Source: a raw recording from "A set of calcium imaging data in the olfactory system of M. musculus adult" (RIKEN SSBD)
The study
In vivo two-photon GCaMP imaging of sensory neuron cell bodies, their axon terminals in glomeruli, and mitral/tufted cells, comparing activity during nasal airflow and during odors at several dilutions.

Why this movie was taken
It is one trial of a concentration series that includes valeraldehyde and benzaldehyde dilutions and no-odor blanks, made so that trials can be compared across odor and dilution. The living mouse is tracheotomized and artificially sniffed, one cycle per 0.6 s (inferred). GCaMP3 reports calcium in mitral/tufted cells, probably their dendrites in glomeruli (inferred). Odor and dilution, valeraldehyde 1:100, are inferred from the file label. Stimulus times were not recorded; the record estimates onset at about 55 s for the series; offset is unknown. Both panels show the same 501 x 24 µm strip (0.66 µm per displayed pixel). Top: fluorescence, fixed contrast, lightly smoothed. Bottom: dF/F against the mean of 48-53 s, 4 µm blur: black no change, red +30%, yellow +80%, white +150% or more, blue -25%, cyan -50%. 198 frames, 0.111 s apart, each the mean of 3 scans, cover 48.0-69.8 s of a 73 s recording. No motion or bleaching correction; detector offset not subtracted. No structure is labelled.

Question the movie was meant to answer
Does mitral/tufted cell calcium change during this trial, and if so where along the strip, when, in which direction and for how long?

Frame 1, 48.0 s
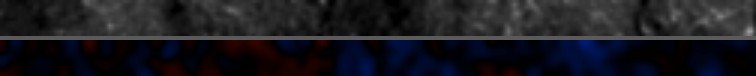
Mitral and tufted cells are the olfactory bulb's output neurons. Each typically sends one apical dendrite into a glomerulus, where its tuft receives glutamate from the axons of sensory neurons that share one odorant receptor. Periglomerular and short-axon cells inhibit both the axon terminals and the tufts, so from other work an odor can raise calcium in some glomeruli and lower it in others. Sensory neurons in mice can also respond to airflow itself, so artificial sniffing, about one cycle per 0.6 s, may sustain rhythmic input before any odor arrives. GCaMP3 reports the calcium that enters with spikes and synaptic depolarization, but it is too slow to resolve single spikes. The trial will test how these cells respond to valeraldehyde, probably at 1:100, with onset estimated near 55 s.

At 48.0 s the cells are at rest before the odor. Resting GCaMP3 fluorescence forms mottled patches with a few fine bright threads, separated by darker gaps; these are probably dendritic tufts in neighbouring glomeruli, with unlabelled cells or vessels between them. Calcium lies close to its baseline mean: one stretch left of the strip's middle is slightly above it, and several stretches beyond are slightly below. Such weak deviations could reflect sniff phase, spontaneous activity, photon noise or slight tissue movement, and one frame cannot separate these.

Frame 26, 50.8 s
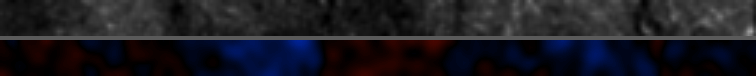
Before the estimated odor onset, part of the mitral and tufted cell population already follows the artificial sniff. In the dark stretch just past the strip's middle and in the brighter compartment to its right, GCaMP3 rises and falls about every 0.6 s, peaking near 48.2, 48.8, 49.4, 50.0 and 50.6 s. The pulse at 48.8-48.9 s reaches about 13% above baseline in both and about 8% in the stretch left of the middle; most of it is gone by 49.1 s, and the later pulses are weaker. The right end follows by about 5%, the left end by 1-2%.

Airflow itself probably drives these pulses: in other work about half of glomeruli respond to airflow without odor, with a strength that depends on the receptor (PMC13116878). A no-odor trial of this series shows the same 0.6 s rhythm in the same two compartments.

The stretch left of the middle also drifts slowly, from about 9% high at 49.4 s to 5% low at 50.8 s, when the dark stretch beside it is slightly high. Their fairly abrupt border suggests separate glomeruli whose tufts receive different input.

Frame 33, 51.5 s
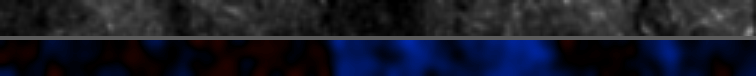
Before the estimated odor onset, the mitral and tufted cells pass through one more sniff cycle, with no sustained response. GCaMP3 is about 4-9% below baseline across the strip right of the left end at 51.0 s. It rises to about 5% above baseline at 51.2 s in the right end and in the compartment right of the dark stretch, then is 8-9% low again by 51.5 s in the dark stretch and that compartment. This pulse comes about 0.6 s after the one at 50.6 s, so airflow-driven input probably continues.

The two neighbouring stretches have swapped signs since 50.8 s: the one left of the middle has drifted back to about baseline while the dark one sits in its sniff trough, with the border in nearly the same place. That fixed border supports separate tissue compartments, probably glomeruli that differ in how strongly airflow drives them.

Such quick falls do not require movement. Purified GCaMP3 at 37 °C releases calcium at about 5 per second, halving in roughly 0.13 s (PMC4630588), and the tissue holds its place in the imaging plane to about 0.1-0.2 µm.

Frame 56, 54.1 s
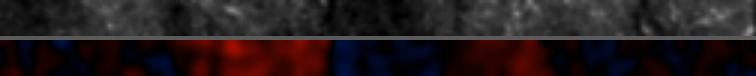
Before the estimated odor onset, the mitral and tufted cells combine sniff-locked pulses with slower, unlocked fluctuations, and compartments differ in which they show. The compartment right of the dark stretch keeps pulsing about every 0.6 s, near 51.8, 52.4, 53.0, 53.6 and 54.1 s, swinging roughly 10-15% each time. The next compartment, beyond a sharp border, instead rises slowly, reaching about 12% at 53.0 s, and is back near baseline by 53.6 s. The stretch left of the middle reaches about 10% at 54.1 s, while the adjoining dark stretch is near baseline.

The left-right reversals across that border therefore arise because one side follows each sniff and the other does not. The sniff-locked tufts probably receive mechanosensitive sensory input; the slower rises could be spontaneous bursting, and similar ones occur in these compartments in a no-odor trial of the series.

Fine threads keep their positions, so lateral movement cannot explain the changes, although movement in depth is untested. The latest rise is no larger than earlier fluctuations, so it cannot yet be called an odor response.

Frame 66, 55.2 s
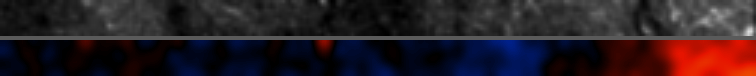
The mitral and tufted cells at the right end now show their first calcium rise clearly larger than the earlier fluctuations. It fits the onset of an odor response, since it falls near the estimated 55 s. GCaMP3 there is near baseline at 55.0-55.1 s and about 30% above it by 55.2 s. The rise fills the last 60 µm or so, with only a weak rise in the adjoining tissue, consistent with one glomerulus whose tufts share receptor input. Probably synchronized sensory-axon glutamate release depolarizes these tufts and makes the cells spike. The fine threads brighten without moving sideways, though a focus shift is not excluded.

Elsewhere the cells only complete their usual sniff cycles. The rise left of the middle is gone by 54.4 s, and another weak pulse passes through the compartment right of the dark stretch and the right end at 54.8-54.9 s. The middle is then mildly low at 55.2 s, about 8% right of the dark stretch. That dip falls where the sniff trough is due and is no deeper than earlier troughs, so suppression is not shown.

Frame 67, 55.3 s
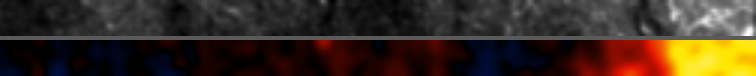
The mitral and tufted cells at the right end are now strongly activated. GCaMP3 there climbs from about 30% to about 80% above baseline in a single 0.1 s step. So steep a rise probably reflects a synchronized burst of sensory input and spiking, with calcium entering faster than the cells clear it. The rise stays filled in to nearly the same border, and the fine threads brighten in place, which supports one strongly driven glomerulus and makes a focus shift a less likely explanation.

The adjoining 40 µm or so, which includes the dark gap, now follows, weaker and slightly later, at roughly 15-30% above baseline. The neighbouring compartment beyond it reaches only about 10%, still within its earlier range. This could be a second glomerulus beginning to respond, but light from the bright right end may contribute close to the border.

Much of the middle has moved from mildly low to slightly high, no more than its earlier fluctuations, so its dip at 55.2 s was not sustained inhibition.

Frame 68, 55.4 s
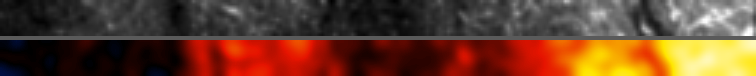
The odor response is now recruiting more mitral and tufted cells, in compartments that start at different times. The right end, which led, climbs further to about 110% above baseline. Its neighbour jumps from about 10% to about 60%, more in its core, with a weaker furrow at the dark gap between them. Two peaks separated by tissue that responds less support a second active glomerulus, so stray light from the right end, which I raised earlier, cannot explain most of its rise.

The stretch left of the middle now averages about 25%, above its earlier fluctuations, and stops sharply at the dark gap on its left. The compartment right of the dark stretch also lifts, to about 20%, just beyond its earlier sniff pulses. The dark stretch between them rises only slightly and the left end stays near baseline, which argues against a shift of the whole field.

This spread over about 0.2 s fits within one sniff. Probably receptors with higher odor affinity drive their glomeruli first and others follow as odor builds up, though local excitation could contribute.

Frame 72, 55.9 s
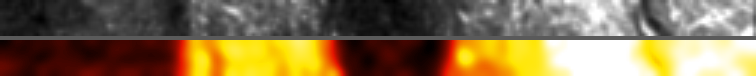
The mitral and tufted cells now respond strongly in several compartments, and the order of strength has changed. The right end pauses near 110% above baseline, while its neighbour overtakes it, reaching about 120% at 55.5 s and 145-150% from 55.6 s. Onset delay and final strength therefore need not go together.

The stretch left of the middle more than doubles to about 64% in one 0.1 s step, then levels off near 80-85%. The compartment right of the dark stretch pauses near 40-50% before climbing to about 73% at 55.9 s, when the right end rises again to about 140%. That second step comes about 0.6 s after the first rise, one artificial sniff cycle, so it probably reflects the next sniff delivering odor.

The dark stretch stays near baseline between sharp borders, and the left end rises only to about 8%, though this already exceeds its 1-2% resting fluctuations. Probably their receptors bind this odor poorly or inhibition offsets their input; the uncorrected detector offset would also understate changes in such dim tissue. No sustained suppression is visible.

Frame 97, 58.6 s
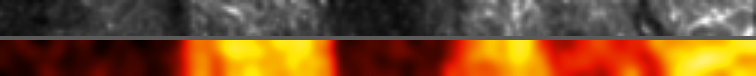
The activated mitral and tufted cells now follow different time courses, with a sniff-by-sniff ripple riding on most of them. The right end's neighbour, the strongest responder, stays near or above 150% until 56.4 s, drops to about 115% by 56.7 s and reaches about 30% by 58.6 s. The right end pulses every 0.6 s, its peaks falling from about 145% at 56.5 s to about 120% at 58.3 s; the 80% at 58.6 s is a trough. The compartment right of the dark stretch peaks near 105% at 56.6 s and still reaches about 80% at 58.4 s. Left of the middle, calcium peaks near 125% at 56.2 s, then pulses between about 50 and 70%.

These separate decays strengthen the case for distinct glomeruli, while the shared ripple shows that odor input still arrives with each sniff. The neighbour's early fall, beside sustained activity, probably reflects receptor-neuron adaptation or local inhibition of its axon terminals and tufts, rather than odor offset alone.

The dark stretch briefly reaches about 23% at 56.1 s and the left end about 16% at 57.2 s, both weak but above their resting fluctuations. No clear suppression appears.

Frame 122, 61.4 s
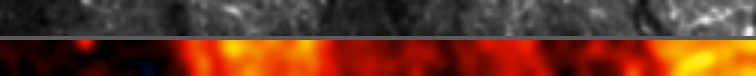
The mitral and tufted cells remain active about 6 s after the first response, but their sniff-by-sniff drive is running down at different rates. The right end still pulses every 0.6 s, yet its peaks fall steadily from about 110% at 59.0 s to 74% at 61.3 s and its troughs to about 50%. Left of the middle, calcium holds near 50-60% on average, dipping to 36% at 60.0 s and reaching 65% at 61.0 s. The right end's neighbour rises again to about 47% at 59.4 s and 30% at 61.0 s, with a fall to about 11% between. One shared odor decay cannot explain these differences; ongoing sniff-driven input, adaptation and local inhibition probably combine differently in each glomerulus. The neighbour's slow rises may be partly spontaneous, since it also rises near 61 s without odor in another trial.

The compartment right of the dark stretch falls furthest, from peaks of about 74% to 22% at 61.4 s. The dark stretch pulses up to 18%, so their border nearly vanishes.

In the otherwise quiet left end, a spot about 10 µm across rises to about 30% at 59.5 s and persists, probably one cell or thick dendrite, although it lies at the strip's edge, where movement could brighten it.

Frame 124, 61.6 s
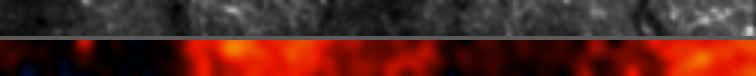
The mitral and tufted cells lose calcium together in the odor-driven compartments, more deeply than in an ordinary sniff trough. The right end falls from about 66% to 48% and then 36% above baseline, below its last trough of about 50%. The compartment right of the dark stretch drops from about 22% to 5%, the right end's neighbour from about 14% to below 10%, and left of the middle from about 48% to 33%. The dark stretch instead rises to about 23% at 61.5 s before easing to 18%, so the border reappears with the dark side higher.

Because the dark stretch does not join the fall, a uniform change in focus or illumination cannot explain it. The end of odor delivery, about 6 s after the response began, is the likeliest cause: the right end also falls sharply at this moment in the trials at 1:300 and 1:900. The offset was not recorded, so this remains an inference, and weaker input between sniffs contributes. The dark stretch's small gain could be release from inhibition by its neighbours. Halving within about 0.2 s is within what GCaMP3 can follow at body temperature (PMC4630588).

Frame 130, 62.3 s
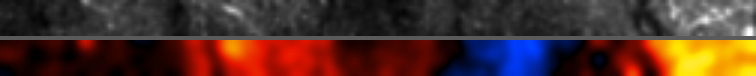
The mitral and tufted cells now split in opposite directions: the right end is driven again while the compartment right of the dark stretch falls below its resting calcium. At the right end GCaMP3 climbs from about 36% to 87% above baseline by 61.9 s, then eases to about 70%, the size and timing of a sniff pulse. Its tufts therefore still receive input, perhaps from odor lingering in the nose, even if delivery has ended.

The compartment right of the dark stretch crosses baseline at 61.7 s and sinks step by step to about -23% in its core at 62.3 s. Before odor it pulsed with every sniff; now the pulse is missing. Probably its airflow drive is lost after strong firing, or inhibition outweighs it. In the 1:300 trial the same core dips by about 10% at this time, and no such dip occurs without odor, which makes a chance focus shift less likely. In other mice, activity after odor offset tends to invert the odor response (PMC13066794).

The dark stretch and the one left of the middle pulse to about 27% and 39% by 61.9-62.1 s, then fall back. The right end's neighbour, once strongest, is near baseline except for a few spots.

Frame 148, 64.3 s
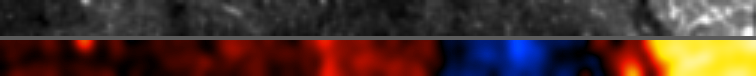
The mitral and tufted cells now hold a divided state: the right end stays strongly active, the compartment right of the dark stretch stays below resting calcium, and the compartment left of the middle slowly relaxes. The right end swings between about 72 and 100% above baseline with every sniff, peaking near 62.5, 63.1, 63.7 and 64.3 s. Left of the middle, calcium falls to about 10% while its sniff peaks shrink from 35 to about 20%.

The low compartment keeps a core near -20 to -25% for about 2 s, outlasting every pre-odor dip, and its sniff pulses, about 15% before odor, have shrunk to about 3%. Loss of both resting calcium and rhythm fits adapted sensory input or strong inhibition; movement is a weaker explanation because the tissue has shifted by only about half a micrometre in the imaging plane.

The dark stretch swings between about 5-12% and 23-30%, peaking near 62.6, 63.2 and 63.8 s, about 0.1 s after the right end. Its pulses are now larger than before odor, so sniff-driven input reaches it well.

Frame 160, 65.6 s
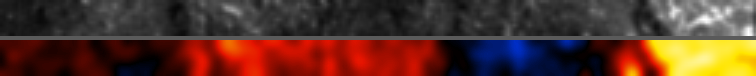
The mitral and tufted cells keep their divided state about 10 s after the first response, with sniff pulses in all active compartments. Left of the middle, GCaMP3 rises to about 24% above baseline at 64.6 s, sags to 11% by 64.9 s and returns to 25% by 65.6 s, so its slow relaxation in my last note was not a final decline. The dark stretch pulses near 64.4, 65.0 and 65.6 s, keeping the sniff period. At 65.4 s it falls to about 5% while its left neighbour rises slightly, which argues against a uniform focus shift.

The right end swings between about 83 and 102%, peaking near 64.9 and 65.5 s, just before the dark stretch. The low core is slowly recovering: it lies mostly between -15 and -23% and eases to about -12% at 65.6 s, as weak sniff pulses return. Sniff-driven input probably persists throughout, while the low compartment emerges from adaptation or inhibition.

The left-end spot fades from about 40% to near baseline by 65.4 s, probably as one cell or dendrite quiets, although it could have left the strip's edge.

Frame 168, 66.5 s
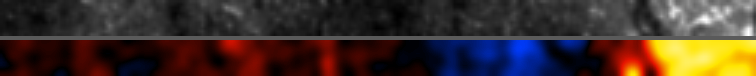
The mitral and tufted cells in the middle compartments pass through another sniff cycle, while the right end stays strongly driven. Between 65.6 and 66.0 s the dark stretch drops from about 22% to 5% above baseline, and its left neighbour from about 25% to 15%. Both rebound to about 20% at 66.2 s, one sniff period after the 65.6 s pulse, then sink by 66.5 s to about 8% on the left and near baseline in the dark stretch. Each sniff probably still delivers input, and these lows are troughs between pulses rather than a loss of the response.

The low compartment follows the pulse too, its core easing from about -18% to -10% at 66.2 s and returning to about -18%. Its sniff pulses, almost absent a few seconds ago, are growing again, which fits airflow-driven input recovering from adaptation or inhibition. The right end peaks near 98% at 66.0 s and falls to about 82%, slightly ahead of the dark stretch, so it is paced by the sniff as well.

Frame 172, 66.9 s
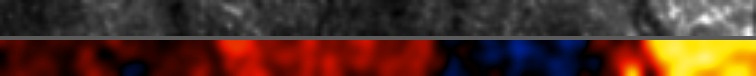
The mitral and tufted cells in the middle compartments are driven again by the next sniff. The dark stretch stays near baseline at 66.6 s, rises to about 11% by 66.7 s and reaches about 19% at 66.8 s, stopping sharply at the border with the low compartment. Left of the middle, the cells follow about 0.1-0.2 s later, reaching about 18% at 66.9 s. This comes about 0.6 s after the 66.2 s rebound, one artificial sniff cycle, so airflow or remaining odor still delivers input.

The low compartment eases in step, its core rising from about -17% to -5% as the dark stretch rises, a larger pulse than in the preceding seconds, so input to its tufts is recovering.

The right end pulses earlier, peaking near 95% at 66.6 s and falling to about 85% by 66.9 s. Right end, dark stretch and left neighbour thus reach their peaks at different phases of the same sniff. In other work, too, mitral and tufted cells differ in latency after each inhalation (PMC6597857). The staggering argues against a uniform focus shift.

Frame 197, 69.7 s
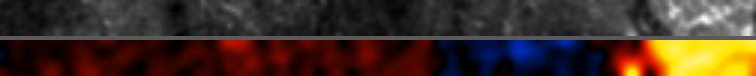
The mitral and tufted cells end the recording still divided: the right end remains strongly raised some 14 s after the response began, while the middle compartments have relaxed close to their pre-odor range. At the right end GCaMP3 pulses between about 80 and 99% above baseline every 0.6 s, easing only slightly. Odor retained in the nose could sustain this drive; in the 1:300 and 1:900 trials the right end also stays high after 61.5 s but declines sooner, as a concentration-dependent after-response would.

Left of the middle, calcium slips unevenly from about 22% to 9%. The dark stretch keeps its sniff pulses, with peaks falling from about 21% to 13%. The low compartment has largely recovered: its core reaches baseline at 68.0 s and slightly above it at 68.6 s, then dips to about -16% at 69.6 s, with sniff pulses of 8-17%, close to their pre-odor size. Recovery of level and rhythm together, as the tissue drifts by about 1 µm, argues against a lasting loss of focus.

At 67.7 s the right end's neighbour briefly rises to about 19%, then returns to near baseline. Similar rises occur there without odor, so this is probably spontaneous.

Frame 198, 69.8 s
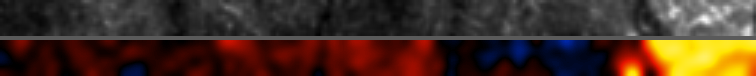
The mitral and tufted cells show no new event in this last 0.1 s, only the rising phase of another sniff pulse in the middle compartments. The dark stretch rises from about 8% to 14% above baseline, roughly 0.5-0.6 s after its 69.3 s peak, in step with the rhythm it has kept all along. The low compartment rises with it, its core now only about 4% below baseline, so its tufts receive sniff-driven input again.

The right end is at about 82%, falling from its own slightly earlier peak, so the recording stops with its drive probably still present. Overall, the cells answered this trial compartment by compartment: one sustained rise, several that faded over seconds, and one late decrease that recovered. A no-odor trial of the same series shows the same resting sniff rhythm but no rise above about 30% in any compartment and no late decrease, so the large changes here fit odor; that it was valeraldehyde still rests on the file label.

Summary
Mitral and tufted cells collect sensory input through dendritic tufts in glomeruli, where local interneurons also inhibit them; GCaMP3 reports the resulting calcium. From 48 to 55 s the cells already pulsed every 0.6 s, the artificial sniff period, by up to about 13% above baseline in the dark stretch and the compartment to its right. At 55.2 s calcium rose at the right end and within 0.2 s in its neighbour, left of the middle and right of the dark stretch. The neighbour reached at least 150% but fell to about 30% by 58.6 s. Left of the middle, calcium peaked near 125% at 56.2 s and faded unevenly. The right end declined sniff by sniff, and the odor-driven compartments dropped together at 61.4-61.6 s, probably as odor delivery ended. The right end then recovered and pulsed between about 70 and 100% to the end. The compartment right of the dark stretch fell to about -25% in its core, lost its sniff pulses, and regained both over the last 5 s. Receptor affinity, adaptation and local inhibition probably explain these different courses, but none was measured.

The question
The movie answers this largely. Calcium clearly changes: the frames from 55.2 to 55.9 s show rises at the right end, its neighbour and both sides of the dark stretch, while the dark stretch and left end gain at most about 23% and 16% during the first 6 s. The right end remains raised for at least 14 s; the other rises fade over seconds, with a shared step down about 6 s after onset. One decrease, right of the dark stretch, begins at 61.7 s, is deepest from 62.3 to 64.3 s, and returns to baseline at sniff peaks by 68.0 s. The tissue drifts by about 1 µm late in the trial, which would change these averages by only a few percent; movement in depth was not measured. A no-odor trial has the same resting rhythm but no rise above about 30% and no late decrease, so odor is the likely cause. Its identity, dilution and offset remain inferred.

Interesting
1. The strongest responder fades early beside a compartment that stays active. This could reflect receptor-neuron adaptation or glomerulus-specific inhibition. I am confident of the difference, unsure of the cause. Imaging sensory terminals and tufts together, with and without GABA-B receptor block, would test it.

2. A compartment first excited to about 105% falls below rest just after the probable odor offset, and its sniff pulses shrink from about 15% to 3% before recovering together with its level. Adapted airflow input or delayed inhibition could do this; a shallower dip at 1:300 and none in the blank suggest that it depends on odor strength. Confidence is moderate, from single trials. Repeats with a calcium-insensitive reference dye would exclude focus shifts, and imaging sensory terminals would show whether their airflow response is lost.

3. The right end's sniff pulses shift earlier relative to other compartments, by roughly 0.07 s during the odor and about 0.15 s by the end. Odor may advance the sniff phase of strongly driven tufts, as a timing code would require; adaptation within each sniff could do the same. Confidence is moderate, because frames are 0.11 s apart. Faster imaging with recorded airflow would test it.

